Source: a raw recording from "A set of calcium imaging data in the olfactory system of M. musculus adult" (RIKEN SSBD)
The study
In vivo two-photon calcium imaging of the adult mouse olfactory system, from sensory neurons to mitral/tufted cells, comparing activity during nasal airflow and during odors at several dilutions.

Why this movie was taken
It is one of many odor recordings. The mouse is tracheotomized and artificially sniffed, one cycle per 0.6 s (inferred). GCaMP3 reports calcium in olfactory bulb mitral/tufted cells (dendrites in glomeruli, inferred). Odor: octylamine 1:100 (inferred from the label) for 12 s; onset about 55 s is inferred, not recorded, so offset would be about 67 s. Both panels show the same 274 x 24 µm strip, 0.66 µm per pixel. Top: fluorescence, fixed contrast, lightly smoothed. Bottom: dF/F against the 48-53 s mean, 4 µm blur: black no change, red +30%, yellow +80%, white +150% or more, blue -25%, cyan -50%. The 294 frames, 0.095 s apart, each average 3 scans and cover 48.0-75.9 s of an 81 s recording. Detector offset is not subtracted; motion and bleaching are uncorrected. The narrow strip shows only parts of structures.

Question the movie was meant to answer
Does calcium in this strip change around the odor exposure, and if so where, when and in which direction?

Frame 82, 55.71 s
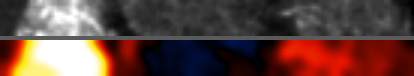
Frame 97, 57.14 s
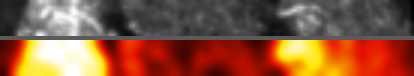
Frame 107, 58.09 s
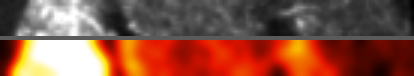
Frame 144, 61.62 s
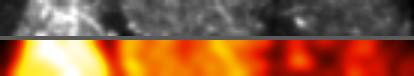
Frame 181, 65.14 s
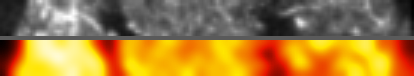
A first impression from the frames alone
Dendrites burst, fall silent and return under inferred steady odor, then reach their highest level after offset. Seen: outer far calcium rises within a few frames from 55.71 s to about +120%, falls to near baseline by 58.1-58.7 s, returns in sniff-sized steps from about 60.7 s, and reaches bursts of +120-138% about 4-9 s after the inferred offset. The first territory declines over the same late period, so a shared brightness or odor-persistence change does not fit. Known: sodium-channel inactivation limiting sensory neuron firing at high concentration has been proposed. Inference: early drive, then block or inhibition, then release as odor washes out. The return before offset is the hard part, because simple adaptation or simple washout does not predict it; inhibition that wanes during odor might. The repeats reported in the notes show the return.

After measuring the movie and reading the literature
Smell-map patch fires, falls quiet, then returns
In all four recordings of one field during a strong smell lasting about 12 seconds, one patch of the mouse brain's smell map fired for a sniff or two, fell nearly quiet for about four seconds, came back while the smell was probably still on, dipped at its probable end, and then became about as active as at first; why is untested.

Untested first: no odor trace, dilution series, blank, drug or sensory-axon movie was available, so the cause below is inference. All counts come from four trials of one field, probably one animal.

Seen. Three territories answer octylamine differently. The near one jumps, then slowly declines while following every sniff. The middle one starts late and climbs. The far one bursts, collapses within about two seconds, stays quiet for about two to four, and rebuilds sniff by sniff. In its outer part 681 of 684 small blocks show burst and lapse and 680 of these return; no block in the other territories passes the same test. The return passes +40% 5.8-6.4 s after onset in 4 of 4 trials. Sniff-locked modulation is 1.3-3.2% in the lapse and 19-25% in the ramp.

Against the first reader. The lapse is incomplete. The late level is only marginally the highest: 398 of 684 outer blocks, and in one trial the late mean is below the burst mean. In the inner part about half the blocks lapse, and one punctum stays bright. All territories dip near inferred offset in every trial, about 12.4-12.9 s after onset in the near and outer far regions. That supports a 12-s exposure and means the late activity is a second rebuilding, not an uninterrupted rise.

Could processing do it? In-plane shifts exist and one method places them during the lapse, but a larger imposed shift changes the signal by under 1%. Scan averaging, saturation and repeated frames do not explain it. Pure axial motion is unlikely, not directly excluded.

Meaning. Overdriven sensory neurons are the best account, about even odds. Conway and colleagues found that a sensitive glomerulus collapses at strong odor and rebounds afterward, saw the collapse in sensory axons, and found it survived block of presynaptic inhibition. Two features differ: calcium here stays above baseline, and the return starts during presumed odor. Adaptation of the receptor current, or a fall in delivered odor, could relieve such a block; neither is shown. Waning bulbar inhibition remains possible; the early negative values in the middle territory are too close to baseline noise to support it, and glutamate imaging argues against it in general.

Standing. Collapse and rebound are known. A return within the exposure was not in what I read, but the source paper could not be opened and may plot these traces. I score it as a repeatable new case of a known kind.

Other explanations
1. Bulbar inhibition that wanes during odor (about 25%). For: all territories dip at offset; the far region lapses while the near one is high. The middle territory's mean of -3 to -10% during the burst (three trials) is weak evidence: baseline SD is about 6% and in trial 8 it was already -12% before onset. Against: mitral/tufted suppression was nearly always matched by reduced glutamate input. Local postsynaptic inhibition was not tested here.
2. Falling delivered odor relieves the block (about 15% as main cause of the return). For: the near territory falls 26-41% from burst to ramp in three trials. Against: adaptation gives the same fall; no odor trace.
3. OFF or decrement-sensitive cells (under 5% as full account): reported, but the return starts about 6 s before inferred offset. May add to the late phase.
4. Motion or focus (under 2%): see artefact tests below; true axial movement has no direct readout.
5. Two cell groups, one burst and one late (about 3%). Burst and late maps correlate only 0.50-0.62, while ramp and late correlate 0.90-0.93 (three trials), so the mix changes; but nearly every outer block takes part in both phases.

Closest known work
Nearest: PMC11633753 (Conway et al. 2024, Sci Adv; opened). Same: mitral/tufted glomerular calcium in urethane-anesthetized mice, rapid collapse of a sensitive glomerulus at strong odor while others respond, rebound after odor; traced to sensory neurons. Different: esters, GCaMP6f, collapse to below baseline, rebound described after the stimulus. Left as possibly new: partial, sniff-locked return about 6 s into a presumed steady exposure, for an amine, and a dip shared by all territories at its probable end.
PMC8059884 (passages opened): glutamate input becomes strongly adapting at high concentration, and facilitating or biphasic in some glomeruli; 2-4 s odors, no collapse with return in passages read.
PMC7198493 (passages opened): depolarization silences sensory neurons lacking OMP; mechanism only.
PMC6397952 (passages opened): mitral/tufted cells responding to concentration decrements; no lapse and return within steady odor in passages read.
PMC6056506 (abstract only): highly sensitive amine receptors set detection thresholds.

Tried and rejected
Artefacts. No repeated frames and no saturated Co pixels in 4 of 4 movies; A saturates in about 0.3%. Against me: one alignment method gave vertical far-region shifts of 0.4-0.6 px that coincide with the lapse, and late sideways drift to 1.25 px in one trial (three trials seen). Log-scaled alignment, less driven by brightness, gave 0.2 px in the lapse and up to 0.95 px late (1.05 px in the middle territory). Shifting the burst image by 1.5 px changes Co by under 1%, so in-plane motion cannot produce a lapse of over 90%. Axial motion is not excluded directly, but the two neighboring territories show no lapse.
Processing. Averaging three scans (0.095 s) blunts peaks but samples each 0.6-s sniff about six times; it cannot make a four-second lapse. Flattened panel: both are the same strip and I used the gray one. Unsubtracted offset lowers percentages but not their order within a region. The excerpt ends at 75.9 s, so the later course is unseen, and the narrow strip may cut glomeruli.
Not used: sniff-phase lags, because the reference territory's phase may shift. A check failed partway and was rerun (17).

